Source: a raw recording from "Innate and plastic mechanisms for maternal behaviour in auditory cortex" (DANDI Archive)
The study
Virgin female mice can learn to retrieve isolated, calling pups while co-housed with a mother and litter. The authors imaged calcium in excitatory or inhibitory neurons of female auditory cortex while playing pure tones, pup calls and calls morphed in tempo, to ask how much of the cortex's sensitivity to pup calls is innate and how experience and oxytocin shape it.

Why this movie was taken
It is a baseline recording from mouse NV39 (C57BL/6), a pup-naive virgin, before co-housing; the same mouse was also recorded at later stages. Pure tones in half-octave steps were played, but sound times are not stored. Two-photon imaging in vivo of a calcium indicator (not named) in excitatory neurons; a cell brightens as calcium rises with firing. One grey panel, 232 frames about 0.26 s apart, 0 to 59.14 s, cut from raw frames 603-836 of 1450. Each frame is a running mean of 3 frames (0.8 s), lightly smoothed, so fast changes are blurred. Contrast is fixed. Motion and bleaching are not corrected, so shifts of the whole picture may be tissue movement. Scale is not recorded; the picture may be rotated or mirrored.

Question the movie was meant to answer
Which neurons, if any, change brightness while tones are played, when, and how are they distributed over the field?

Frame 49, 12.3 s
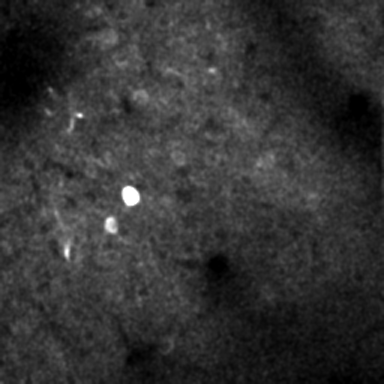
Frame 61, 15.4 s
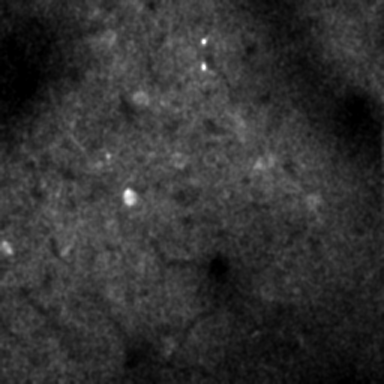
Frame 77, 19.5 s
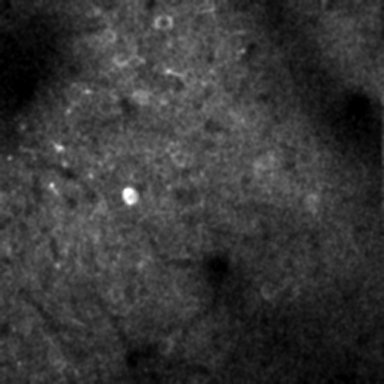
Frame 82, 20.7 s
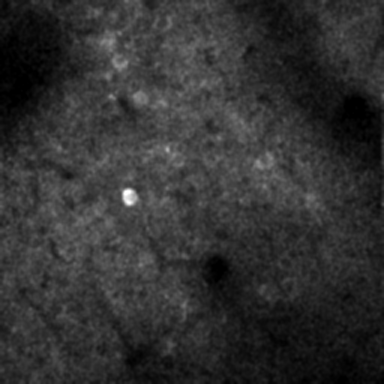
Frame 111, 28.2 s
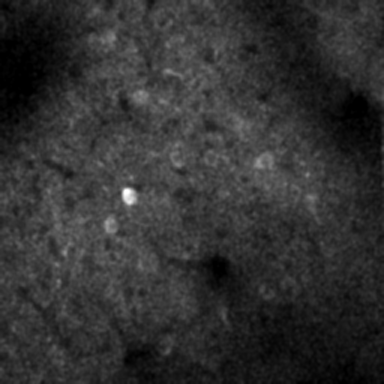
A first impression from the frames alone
A recurring group that joins in different combinations and orders. Frames: all four are bright near 12 and 42 s. A less noticed partial version occurs at 26.9 s, when the compact neuron is saturated, the elongated body is lit and the branched neurite is faintly visible, but the neighbour appears only by 28.2 s. At 50.2-50.7 s the branched neurite brightens while the compact neuron is near rest. Inference: the members probably share an input but are not one unit. The independent flare at 50.7 s argues against the neurite simply being a process of the compact neuron.

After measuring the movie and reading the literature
Four auditory cortex structures light in varying combinations
In one minute of recording from a mouse's hearing cortex, four bright structures flared at shared moments in changing combinations, and when the same spot was filmed later only one pair still clearly flared together more than chance.

What cannot be shown comes first. Whether one tone recruits this group is untestable: sound times are absent and no tone period could be recovered. The full recording is unavailable. The four structures were chosen because they coincided. In the only other session of this field the four-member group did not reappear.

The described events are real: all four lit near 12 and 42 s, a partial version at 26.9 s with the neighbour following about a second later, and the neurite alone at 50.7 s.

Event timing gives the reader more support than amplitude does. Of 13 episodes, 8 hold at least two members, in four different combinations. Within 0.51 s, the elongated cell shares 5 of its 8 events with the neighbour and 6 with the compact neuron, and 4 of 5 neurite events coincide with the elongated cell (each p 0.005 against shifts). Elsewhere 4 of 28 ROI pairs pass p<0.05. Amplitude correlation had hidden the compact neuron because its signal is clipped.

Several measurements oppose a firm group. With stricter peak detection several pairs lose significance, including neighbour-elongated (p 0.10) at prominence 0.4. Without the two big episodes the neurite's correlations are -0.06 and 0.14. Compact-neuron and neighbour events coincide with peaks elsewhere in the field, so part of the timing may be a wider tone or state moment.

In the later session, after retrieval began, the neighbour and elongated cell are recognisable. They correlate at 0.55 and share 4 of 6 elongated-cell events (p 0.010), but after the opening burst the correlation is 0.28 (p 0.10). The neurite shares 0 of 2 events with either. The compact neuron had one event.

The neurite is probably not a process of the compact neuron. It is probably not a dendrite of the other two either, since each flares without it; rare branch-only events prevent exclusion.

Could processing have made this? The three-frame mean blurs order and can merge events under about 0.8 s apart, but circular shifts keep that blur, and every-third-frame sampling leaves the pair's correlation at 0.70-0.73. Display clipping affects the compact neuron. The single plane hides the neurite's parent. The excerpt, 234 of 1450 raw frames, leaves few events and may overstate or miss coupling.

Shared input is inferred, its source untested. Local modules with changing members and a few persistent links are already published for mouse auditory cortex (PMC6968873). Only this instance is new. The source paper could not be opened.

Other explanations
1. Field-wide moments (tones or arousal), no special group. For: C and N events coincide with other ROIs' peaks; 6 of 32 group-to-other pairs pass p<0.05, all C or N with ROIs 1, 2, 5. Against: E and B are not tied to them; N-E r stays 0.68 after removing the other ROIs' mean. Not exclusive with shared input. 0.4 as the main cause.
2. Chance plus selection by eye. For: 3 to 6 coincidences per pair, threshold-sensitive. Against: five of six pairs p<0.02 at the default threshold; N-E repeats in session two. 0.25 for the group.
3. B is a dendrite of E or N. For: E-B 4/5 of B events; spots at (50,91), (47,113), (60,184) track B (r 0.93, 0.92, 0.74) and suggest an arbor extending towards E. Against: B 0.13 when E is 0.86 (58 s) and 0.02 when N is 1.33 (22 s); B 0.72 alone at 50.7 s; session two 0/2. 0.12. Process of C: 0.02. An out-of-plane cell is more likely (inference).
4. Movement. Shift 1.8 px near 13 s, none at 42 s; largest |r| of a trace with shifts is 0.33. 0.03.
5. Neuropil or bleed-through. Control spots around C correlate -0.01 to 0.16 with C. In session two control spots correlate -0.23 to 0.23 with N against 0.51 at C. 0.03.

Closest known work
Nearest: PMC6968873 (opened in passages): two-photon spontaneous activity in mouse auditory cortex over weeks; compact correlation modules that change over days, with a small set of cells keeping its connections. Same: nearby correlated cells, a pair that may persist, changing partners. Differs: spontaneous activity, many cells, repeated sessions. Left as new: only this instance, in one mouse, under tones and then pup calls.
PMC6017807 (opened in passages): rat primary auditory cortex ensembles; about 23% of neurons belong to several; 82% of pairs within 200 um. Differs: electrophysiology, 10 ms bins, anesthesia.
PMC12685297 (opened in passages): repeats of one sound recruit different subsets of co-tuned neurons in mouse auditory cortex. Same: varying combinations. Differs: known tones.
PMC8376248 (opened in passages): visual cortex ensembles with core cells and rotating members.
PMC6821494 (opened in passages): most dendritic events coincide with global ones, independent ones are rare; bears on B.
PMC8387235 (opened in passages): virgin co-housing study; no matching analysis in the passages seen.

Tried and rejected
Rejected: my own first reading that C overlaps by chance, because clipping flattens its amplitude while event timing couples it to E and N. Tone timing: spectra gave weak, disagreeing periods (2.1, 3.8, 5.2, 9.1 s), so events could not be assigned to tones. Constant order: whole-trace lag of B behind E is 3 frames, but N/E order reverses between big episodes. Closed group of four: cells at (196,179) and (189,251) also join near 42 s (2.21, 1.50). Correlated pairs are ordinary: 17.7% of 351 ROI pairs pass p<0.05 here; 15.4%, 15.3% and 28.6% (of 28 pairs) in the other three movies. General persistence: correlation of baseline with session-two correlations over 320 mapped pairs is 0.06. Not possible: raw frames outside this minute (full-recording joint-event test) and tone frequency.

